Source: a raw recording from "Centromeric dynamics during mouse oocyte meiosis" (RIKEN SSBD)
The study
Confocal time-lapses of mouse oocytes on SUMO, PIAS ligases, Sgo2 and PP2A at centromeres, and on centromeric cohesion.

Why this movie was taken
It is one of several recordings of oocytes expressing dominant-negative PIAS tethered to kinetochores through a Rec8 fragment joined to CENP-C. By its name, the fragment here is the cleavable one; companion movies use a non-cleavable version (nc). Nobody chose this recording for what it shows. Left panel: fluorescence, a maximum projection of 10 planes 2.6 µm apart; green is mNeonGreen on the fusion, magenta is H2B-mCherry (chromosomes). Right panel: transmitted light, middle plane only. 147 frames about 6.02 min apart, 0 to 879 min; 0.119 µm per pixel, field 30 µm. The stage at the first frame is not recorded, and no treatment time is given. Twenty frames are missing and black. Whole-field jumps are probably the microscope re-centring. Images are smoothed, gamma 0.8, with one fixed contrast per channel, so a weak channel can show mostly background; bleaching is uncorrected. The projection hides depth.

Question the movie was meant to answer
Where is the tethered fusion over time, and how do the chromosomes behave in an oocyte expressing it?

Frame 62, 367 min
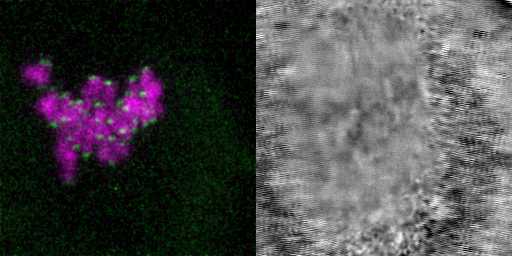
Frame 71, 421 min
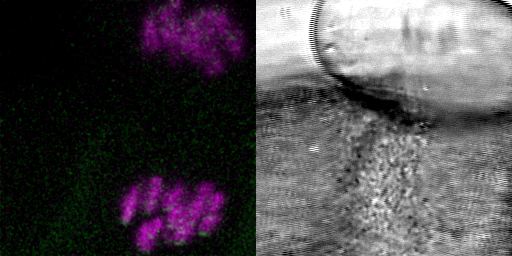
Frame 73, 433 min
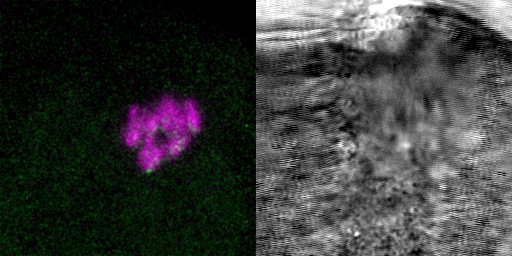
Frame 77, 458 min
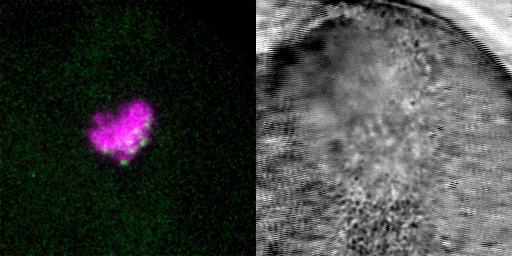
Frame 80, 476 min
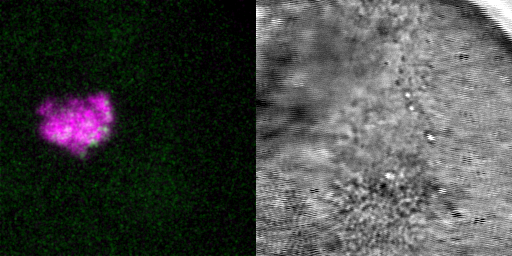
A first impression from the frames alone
Cleavable tether leaves late and only partly at anaphase I. Seen: homologues are already apart at 415 min with fusion foci almost as bright relative to H2B as at 409. Foci dim at 421 and by 433 have lost roughly 40%, yet many remain. The notes record smaller losses in two non-cleavable companions. Inference: separase probably cuts the kinetochore-tethered Rec8 fragment later or less completely than arm cohesin, perhaps because the tether sits within the zone protected by Sgo2-PP2A. If so, the supposedly cleavable control keeps dominant-negative PIAS at kinetochores into meiosis II, which complicates comparison of the two constructs.

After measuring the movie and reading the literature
Kinetochore tether dims briefly, then recovers, after anaphase
In a mouse oocyte, a protein tied to chromosome attachment sites by a supposedly cuttable link dims by about 40% just after chromosomes separate but recovers within about an hour, and three oocytes with each link are too few and too variable to show that cutting caused it, let alone that cutting was late.

The tests that would show cutting or protection, namely separase or Sgo2 perturbation and a two-colour tether, are not in this dataset. The one test available, cleavable against non-cleavable, does not separate the constructs.

At anaphase I separase cuts arm cohesin while Sgo2-PP2A spares cohesin near centromeres (established). These oocytes carry dominant-negative PIAS on CENP-C through a Rec8 fragment, by name cleavable. The first reader proposed that it leaves late and incompletely because it is protected.

Seen in the main movie: homologues are apart at 415 min. Per-kinetochore green, in units of the preceding frames, is 0.84 at 415, then 0.57, 0.73 and 0.59 by 433. Foci remain: 17 in the following hour and about 19 in meiosis II, against about one by chance. But integrated green over H2B is already down at 415, so lateness depends on the measure. By 470-488 min per-kinetochore signal is back to 0.89-1.02, though telophase crowding may inflate it.

Dimming after separation occurs in 3 of 3 cleavable and 3 of 3 non-cleavable oocytes. Over one to three frames the oocyte means are 0.53, 0.41 and 0.39 against 0.56, 0.67 and 0.71. These do not overlap, but p is 0.10, the smallest possible, and all L50 values are edge-cropped. Matched for local H2B p is 0.50; including the first separated frame, 0.30; at +4 to +12 frames, 0.70. Retained sets alone do rank by construct. A modest cleavage component is thus allowed but not shown.

Could the projection have produced it? Yes, in part. Simple in-plane blur is excluded because spots do not spread. Loss in depth between planes 2.6 µm apart is not excluded: in non-cleavable L25 one separated set falls to 0.20-0.35 while its partner stays at 0.82 or above. Display clipping of H2B affects telophase ratios.

A further fall at meiosis II entry is of equal size in both constructs, and meiosis II spot counts overlap (7-20 cleavable, 7-27 non-cleavable). No construct-specific late cut is visible.

The nearest paper opened, PMC8629431, shows endogenous centromeric REC8 shielded until late telophase I, which makes the protection idea reasonable but does not test it here. The probable source, Ding et al. 2018 (cited in PMC12436617), was not available. What survives is a caution: in the three cleavable oocytes counted, the tether does not visibly clear kinetochores, weakly so in L43, and foci present in meiosis II may be uncut or newly loaded.

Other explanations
1. Partial separase cutting followed by refilling from cytoplasm, no special delay. About 35%. For: +1..+3 means do not overlap between constructs (3 against 3, p 0.10); L43 stays at 0.42-0.60 to +7 frames while non-cleavable L25's retained set is 0.87-1.06 at +4..+7. Against: no difference when H2B-matched (p 0.50) or at +4..+12 (p 0.70); cleavable main, L43 and L50 return to 0.86-1.32 by +10..+12; cutting was not perturbed.

2. Cutting delayed by Sgo2-PP2A near the kinetochore (the first reader's reading). About 10%. For: endogenous centromeric REC8 is protected until late telophase I (PMC8629431); at the first separated frame the constructs do not differ (cleavable 0.84, 0.85, 0.67; non-cleavable 0.93, 0.64, 0.31). Against: integrated signal is already down at that frame in main; no construct-specific step at telophase or meiosis II entry; arm-cohesin cleavage was never measured.

3. Bleaching or steady decay alone. About 5%. Both constructs decline before anaphase by 0.4-3.4% per frame, too slow for the step and unable to give recovery.

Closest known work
PMC8629431 (Ogushi 2021; opened, passages read), the nearest: endogenous centromeric REC8 in mouse oocytes survives anaphase I under SGOL2 and is cleaved by late telophase I. Same: a centromere-sited Rec8 substrate persisting after homologues part. Differs: intact cohesin, not a CENP-C-tethered fragment. Left as new: only that a nominally cleavable CENP-C tether remains visible on kinetochores in meiosis II, in the 3 oocytes counted, and even this may be in the unread source.

PMC12436617 (passages read): separase sensor and protection in oocytes; cites Ding 2018 for SUMO/PIAS in keeping pericentromeric cohesin after anaphase I. Its sensor is Scc1-based and chromosomal.

PMC9656630 (review; passages read): Rec8 biosensor cleavage needs S482 phosphorylation by Aurora B/C. No CENP-C tether in the passages read.

PMC8013787 (opened, no match for sensor, CENP-C or SUMO): its abstract concerns deprotection in meiosis II.

Ding 2018 (not available): probable source.

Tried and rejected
Integrated green/H2B as sole measure: at +1..+3 in L43 it moves from 0.75 to 1.44 with background choice. Spot/H2B at telophase: H2B rises to 1.5x and partly clips, so this ratio exaggerates loss. Bleed-through: excluded. In-plane blur: excluded by spot concentration. Residual foci as noise: rejected in main and L50 (17-20 spots against 1.4-1.7 by chance); weak in L43 (7-9 against 1.5-1.7). Meiosis II retention as a construct difference: not seen; non-cleavable L18 keeps 7-9 spots, L25 27. An earlier claim that construct-dependent loss was likely: withdrawn after the all-set and H2B-matched tests. Limits: L27 leaves the field soon after anaphase; L18 and L50 leave it in part; edge sets are included in the all-set test and L50's +1..+3 values are all edge-cropped.

